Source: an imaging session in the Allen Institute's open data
# VIP cells meet new pictures: a surge at the top of visual cortex, and another when the pictures stop

A mouse is running in front of a grey screen. Near the surface of its primary visual cortex, six inhibitory neurons are almost silent, although they belong to a class best known for being active during running. Then pictures it has never seen begin to flash. Within seconds the six cells are about six times as bright as at rest. Ten minutes later the same pictures, at a similar running speed, usually do little to them. Cells of the same class 150 µm deeper keep most of their activity.

An hour on, the flashes end. The mouse is standing still and its pupil is small, yet cells across two visual areas erupt together. Between these two moments the population follows a fairly simple rule: it responds strongly when the right picture coincides with running. This account follows 115 of these cells through one session in one mouse.

## The circuit and the experiment

The cells are VIP interneurons, named for the vasoactive intestinal peptide they make. Other work has shown that they inhibit somatostatin (SST) interneurons, which inhibit the excitatory pyramidal cells. Active VIP cells can therefore release the cortex from inhibition. SST cells inhibit VIP cells in return, so the two classes compete (Millman et al., 2020, eLife). Experience changes how VIP cells behave. Novel pictures drive them, whereas familiar pictures suppress them and leave them to ramp up in the gaps between flashes (Garrett et al., 2020, eLife).

This session caught a trained, seven-month-old male mouse on its first day with eight new natural pictures. A picture flashed for a quarter of a second every three quarters of a second, and licking when it changed earned water. About 4% of flashes were omitted, something the mouse had met in earlier sessions. Five minutes of grey screen came before and after the hour-long task, and a short film closed the session. The mouse performed poorly, reporting 62 of 290 changes and largely giving up after 40 minutes, though it licked on only 1 of 44 sham changes. It ran steadily at first and later alternated between standing and sprinting.

Two-photon imaging of the calcium indicator GCaMP6f followed 81 cells in primary visual cortex (V1), at depths of 75, 150 and 225 µm. Another 34 lay in the neighbouring lateromedial area (LM), at 150, 225 and 300 µm. Below, "activity" is fluorescence above a cell's resting level, as a percentage of that level. A "flash response" is the further rise just after a picture appears.

As expected with novel pictures, flashes drove 97 of the 115 cells and suppressed 8. Responses were half grown about 0.15 s after picture onset and peaked at 0.3 s. Only VIP cells were recorded, so every mechanism offered below is an inference.

## 1. The shallowest cells lose most of their response within minutes

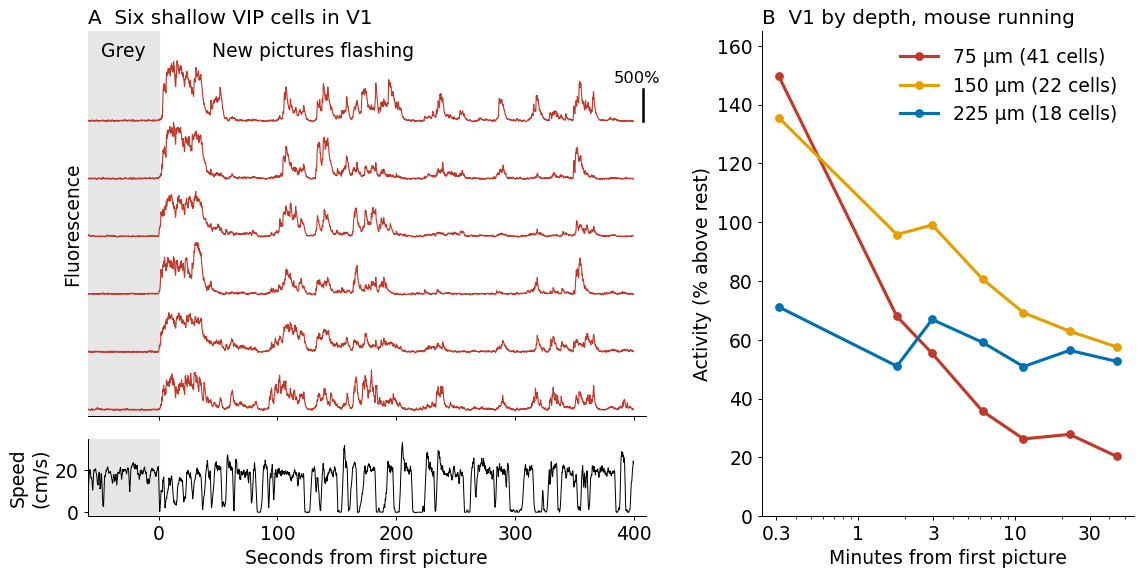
*A: the six most active cells at 75 µm as the task begins. B: mean activity at three depths for the four pictures that opened the task, during running.*

While the mouse ran in front of the grey screen, V1 cells at 75 µm averaged 10% above rest. In the first 36 seconds of pictures they averaged 150%. Of these 41 cells, 28 reached their highest sustained activity of the whole task within its first 40 seconds. The task happened to open with the four pictures that drove V1 best, and the abrupt drop at 36 seconds came with a switch to a weak one. But even for those four pictures, the surge had halved by the second minute and levelled off by about the tenth.

Deeper V1 cells also rose at the start, but they lost less. For the same pictures, and with the mouse running at moderate speed, activity after minute ten was 18% of its opening value at 75 µm, 50% at 150 µm and 79% at 225 µm. The six most active shallow cells went from 7% above rest on grey to about 520% in the surge and 33% later, with occasional bursts of up to 300%. The other 35 shallow cells also faded, from 87% to 26%. LM showed no such orderly gradient: it kept 61% at 150 µm and 44% at 225 µm, and its seven deepest cells hardly surged at all.

Running and pupil size do not explain the decline. The mouse ran slightly faster in the later comparison (17 against 14 cm/s), and its pupil differed by under 2%. Free water was given on the first few changes, but shallow activity had already passed 100% before the first drop. The focus appears to have drifted over the hour, and four of the six cells had dimmed greatly by the end. But the fade was nearly complete while all six were still clearly in view, and shallow cells that stayed bright faded just as far, to 17%. During the closing film the shallow population briefly reached 181%, against a peak of 222% at the start.

A plausible cause is a fast-habituating input to the top of the cortex, where feedback and neuromodulatory axons are dense. Alternatively, shallow cells may have a high threshold, so that a modest fall in a common input silences them first. Whether the trigger is novelty itself remains open, because the pictures also marked the start of the task.

## 2. V1 cells agree on which pictures matter

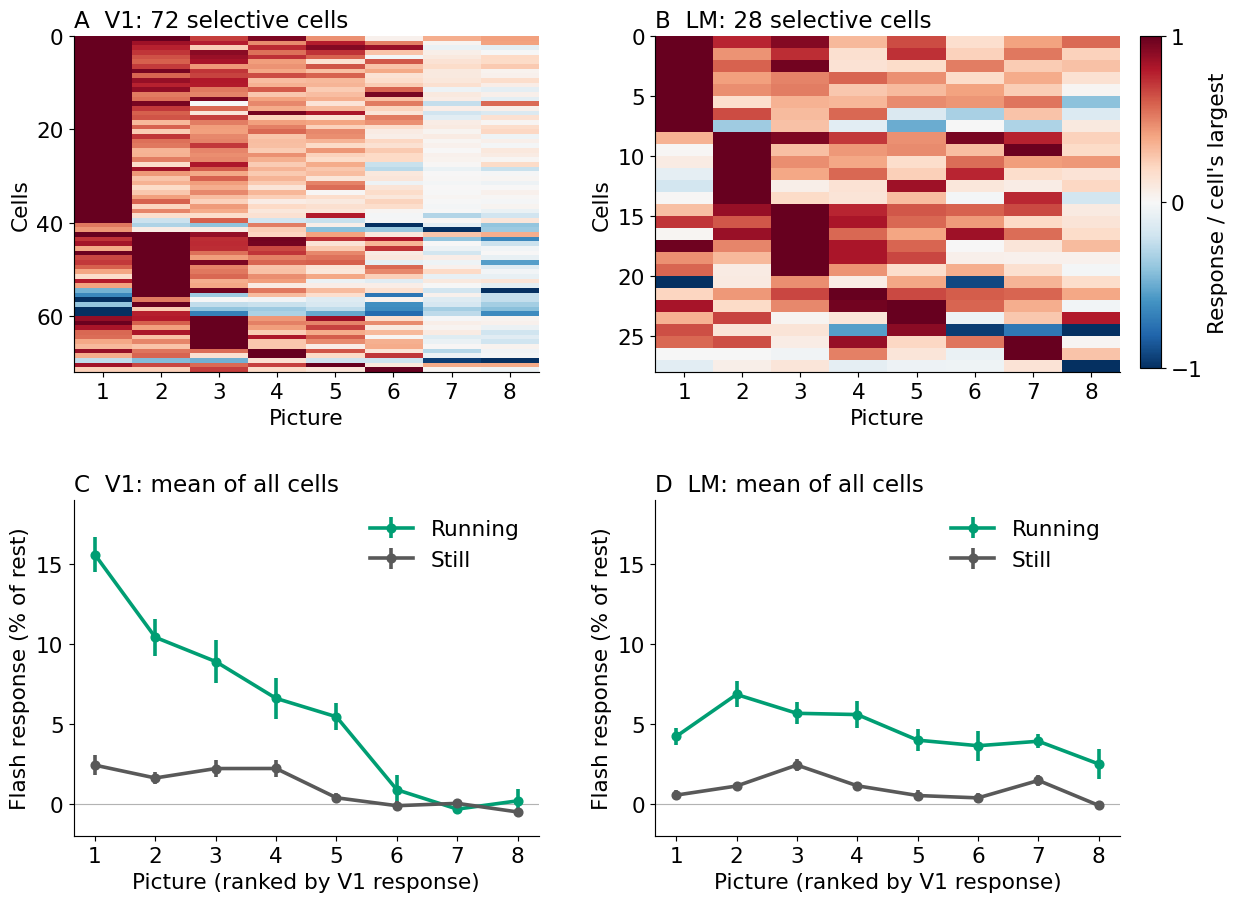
*A, B: each row shows one cell's responses to the eight pictures during running. C, D: mean responses after the first ten minutes, running and still, with standard errors.*

Most cells distinguished the pictures: 72 of 81 in V1 and 28 of 34 in LM responded more unevenly than shuffled picture labels would allow. In V1, however, they largely made the same distinction. Forty-two of the 72 preferred one picture, where an even split would give nine, and 18 more preferred the runner-up. The best picture drew a mean flash response of 16%. The three worst drew 1% or less.

On separate sets of trials, the preferences of two different V1 cells correlated at 0.47, against 0.80 for a cell with itself. LM cells were nearly as reliable (0.75) but far more individual (about 0.1 between cells). The contrast held at the two depths sampled in both areas, 0.62 against about 0.1. The three pictures that failed in V1 all drew responses in LM, whose imaged patch may view a different part of the screen. Glow from the surrounding tissue did not create the agreement, since the V1 ranking survived subtracting all of it.

The imaged patch of V1 views one small part of each picture. Its VIP cells probably pool input from many nearby excitatory cells, and so report some common property of that part. Local contrast is a candidate, because VIP cells favour weak contrast and SST cells strong contrast (Millman et al., 2020). The pictures were not available to test this. The ranking had no clear bearing on the task. The mouse reported 16% of changes to the three ineffective pictures and 25% of changes to the rest, a gap that could be chance.

## 3. Running multiplies the response about fivefold

For the five most effective pictures, the mean V1 flash response was 1.8% when the mouse stood still and 9.3% when it ran. That is a factor of about five (95% interval, 4.1 to 6.8). For the other three pictures it stayed near zero in both states, although running roughly doubled the steady activity between flashes. LM responses rose by a similar factor, from 1.1% to 5.3%. In all, 107 of 115 cells responded more during running.

In V1, picture and running combined more like a product than a sum. Letting running scale each picture's effect predicted 29% of the flash-to-flash variation in held-out trials, against 22% for simple addition. In LM, where the pictures differed less, both rules predicted 16%. One scene of the film, about five seconds in, showed a similar dependence. It raised V1 activity to between 59% and 151% on the five showings when the mouse approached it at over 20 cm/s. On the other five, activity reached only 3% to 17%.

The running effect remained when pupil size and gaze direction were matched (9.4% against 1.4%). Arousal did matter in its own right: in the still mouse, responses were 0.4% with a small pupil and 2.9% with a large one. And faster was not always better. Responses peaked at 13% around 15 to 25 cm/s and fell to 7% above 35 cm/s.

Locomotion is known to enhance the visual responses of VIP cells, especially to small stimuli (Dipoppa et al., 2018, Neuron). A likely mechanism is that a state signal, perhaps acetylcholine, brings the cells close enough to threshold for visual input to fire them. Their inhibition of SST cells could amplify the result, although in that study running enhanced SST responses too. Calcium indicators exaggerate bursts, so the gain in spikes may be smaller than fivefold.

## 4. On a blank screen, a sprint can briefly turn the cells down

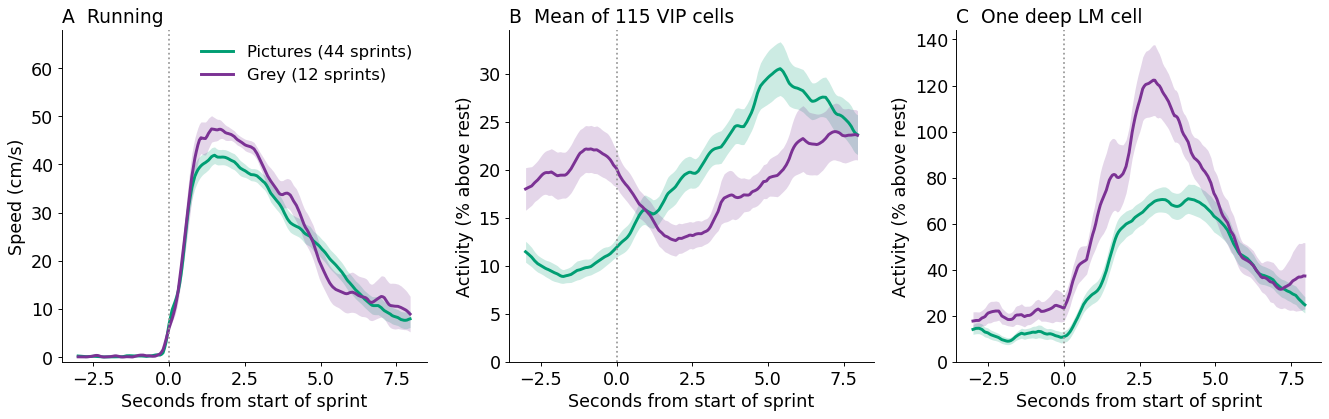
*Sprints from the last 20 minutes of the task (green) and from the grey period just afterwards (purple). Shading shows standard errors.*

If running simply excited VIP cells, every sprint should raise their activity. Late in the task it usually did. Mean activity rose from 10% to 19% over the first few seconds, and increased in 39 of 44 sprints. It peaked about five seconds in, when the mouse was already slowing.

Minutes later, on the grey screen, similar sprints had the opposite effect. Activity fell from 20% to 14%, dropping in 10 of 12 sprints and in 97 of 115 cells. Without a sprint, it fell only a third as far from the same starting level. It recovered as the mouse slowed, so that over this whole grey period running and standing came with about equal activity. Movement of the brain is an unlikely cause, since sprints of similar speed gave opposite signs in the two settings.

One LM cell at 300 µm behaved as a textbook running cell. It rose in all 12 grey-screen sprints, on average from 20% to 97%. Over the later part of the session it tracked speed better than any other cell, with a correlation of 0.54 against a median of 0.10.

The dip is at odds with the usual finding that locomotion activates most VIP cells on a grey screen (Dipoppa et al., 2018). It also differs from this mouse's first grey period, when steady, slower running came with more activity than standing (24% against 9%). It may be peculiar to abrupt, fast sprints from an already active baseline. One guess is that sprints also recruit SST cells, which the same study found to be excited by running on grey, and that without visual drive the VIP cells briefly lose the competition.

## 5. A change boosts the cells whether or not the mouse reports it

The first flash of a different picture drew a response 2.5 times that of a repeat in V1 and 3.0 times in LM, for the same picture and running state. The boost was significant in 95 cells, and no cell showed the reverse. Each flash rides on the fading calcium signal of the one before, and with that allowed for, a change drew roughly twice the usual response. The boost lasted a single flash: the second presentation drew an ordinary response.

The boost did not predict the mouse's choice. In the first 40 minutes, with the mouse standing still beforehand, responses averaged 5.5% on 35 detected changes and 4.9% on 36 missed ones, a difference well within chance. Nor was there a detectable population rise while the mouse drank. Reward does recruit VIP cells across the cortex during initial learning of a task (Szadai et al., 2022, eLife), but this mouse already knew the rules.

An unchanged picture returning after an omitted flash was also boosted, but only to about 1.4 times the usual response once the fading signal is allowed for. Recovery from adaptation in the cells' inputs could explain both boosts, since the inputs for a different picture have rested longer, but a separate signal for change is not ruled out.

## 6. A few cells fill short gaps, and most join in when the gap goes on

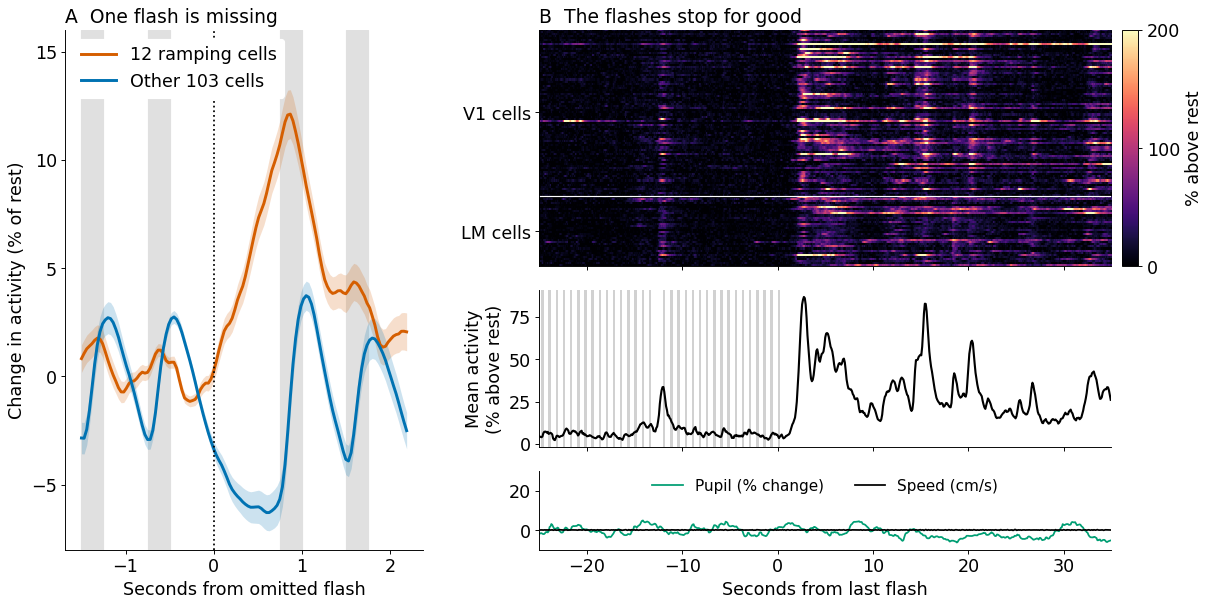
*A: mean activity around 181 omissions; grey bars are flashes. B: every cell at the end of the task, with the population mean, pupil and speed below. The small burst near −12 s follows an omitted flash.*

When one flash was omitted, the signal in most cells simply went on fading from the last picture, significantly so in 66. Twelve did the opposite. They climbed by about 9% through the gap and turned down once the next picture arrived. Cells picked for ramping on half the omissions ramped almost equally on the other half. They occurred in both areas and included five of the eight cells that pictures suppressed. This is the pattern described for familiar pictures, yet here it was already present in the first ten minutes with new ones, at about half its later size. Both modes can therefore coexist in one circuit, largely in different cells.

The end of the task provided a much longer gap. For about a second after the last flash, little happened. Then activity rose in all six imaging planes, from a mean of 6% to a peak of nearly 90% between 2.5 and 3 seconds. Seventy-eight cells exceeded anything they had done in the preceding minute. Further bursts followed, and activity over the next half minute averaged more than four times its previous level.

The mouse had not run for 69 seconds and did not start for another 41. It did not lick and the imaged tissue was steady, although facial movements were not examined. Its pupil stayed the same size, whereas it widened in the few comparable bursts without running during the task. This was a single event, but it had small forerunners. Three of the 181 omissions raised mean activity by more than 20% of rest, all in the last nine minutes and all with the mouse still.

The quietness of VIP cells in a still mouse may therefore be partly imposed by the flashes. On this reading, each picture brings both excitation and a longer-lasting inhibition, perhaps from SST cells. A few VIP cells escape within the 1.25 seconds of grey that an omission provides, and the rest need about two. Electrical recordings in this task likewise suggest that cortical omission ramps are an aftereffect of the previous picture (Nitzan and Buzsáki, 2025, Science Advances). A signal of violated expectation could also produce the eruption, and one event cannot separate the two ideas.

## 7. The cells fluctuate together across areas

Much shared activity remained after allowing for picture, running, pupil, gaze, licking and tissue motion. Pairs of cells still correlated at 0.30 within V1, 0.21 within LM and 0.18 between the areas, against zero when their traces were shifted in time. The two area averages correlated at 0.65. One common pattern carried 28% of the remaining variation, where chance would give about 2%. Removing all background glow lowered the pair correlations only slightly.

Distance mattered little within a V1 plane: neighbours within 75 µm correlated at 0.37 and cells over 250 µm apart at 0.31. The six shallow surge cells, though spread over 300 µm, stayed more tightly linked to each other (0.54) than to the rest of their plane (0.34), long after the surge had passed. The seven deepest LM cells were nearly independent of V1 (0.08, against 0.21 for shallower LM cells), but they were dim and only loosely linked to each other too (0.13).

A widely broadcast input that pupil and running only partly reveal is the probable source of the common fluctuation. The surge cells may be a distinct kind of VIP cell. Molecular subtypes of interneuron are known to differ in how brain state affects them (Bugeon et al., 2022, Nature), but subtype was not measured here.

## What this suggests

In this mouse, VIP activity depended on which picture was shown, how recently it had been seen and whether the animal was moving. If these cells disinhibit their neighbours as they do in other experiments, the release in V1 would be strongest for particular pictures, during moderate running, and just after a change. At the very top of the cortex it would be concentrated in the first minutes of the task. The depth gradient rests on one field of view per depth, and the closing eruption on one event, so both need confirming in other animals.

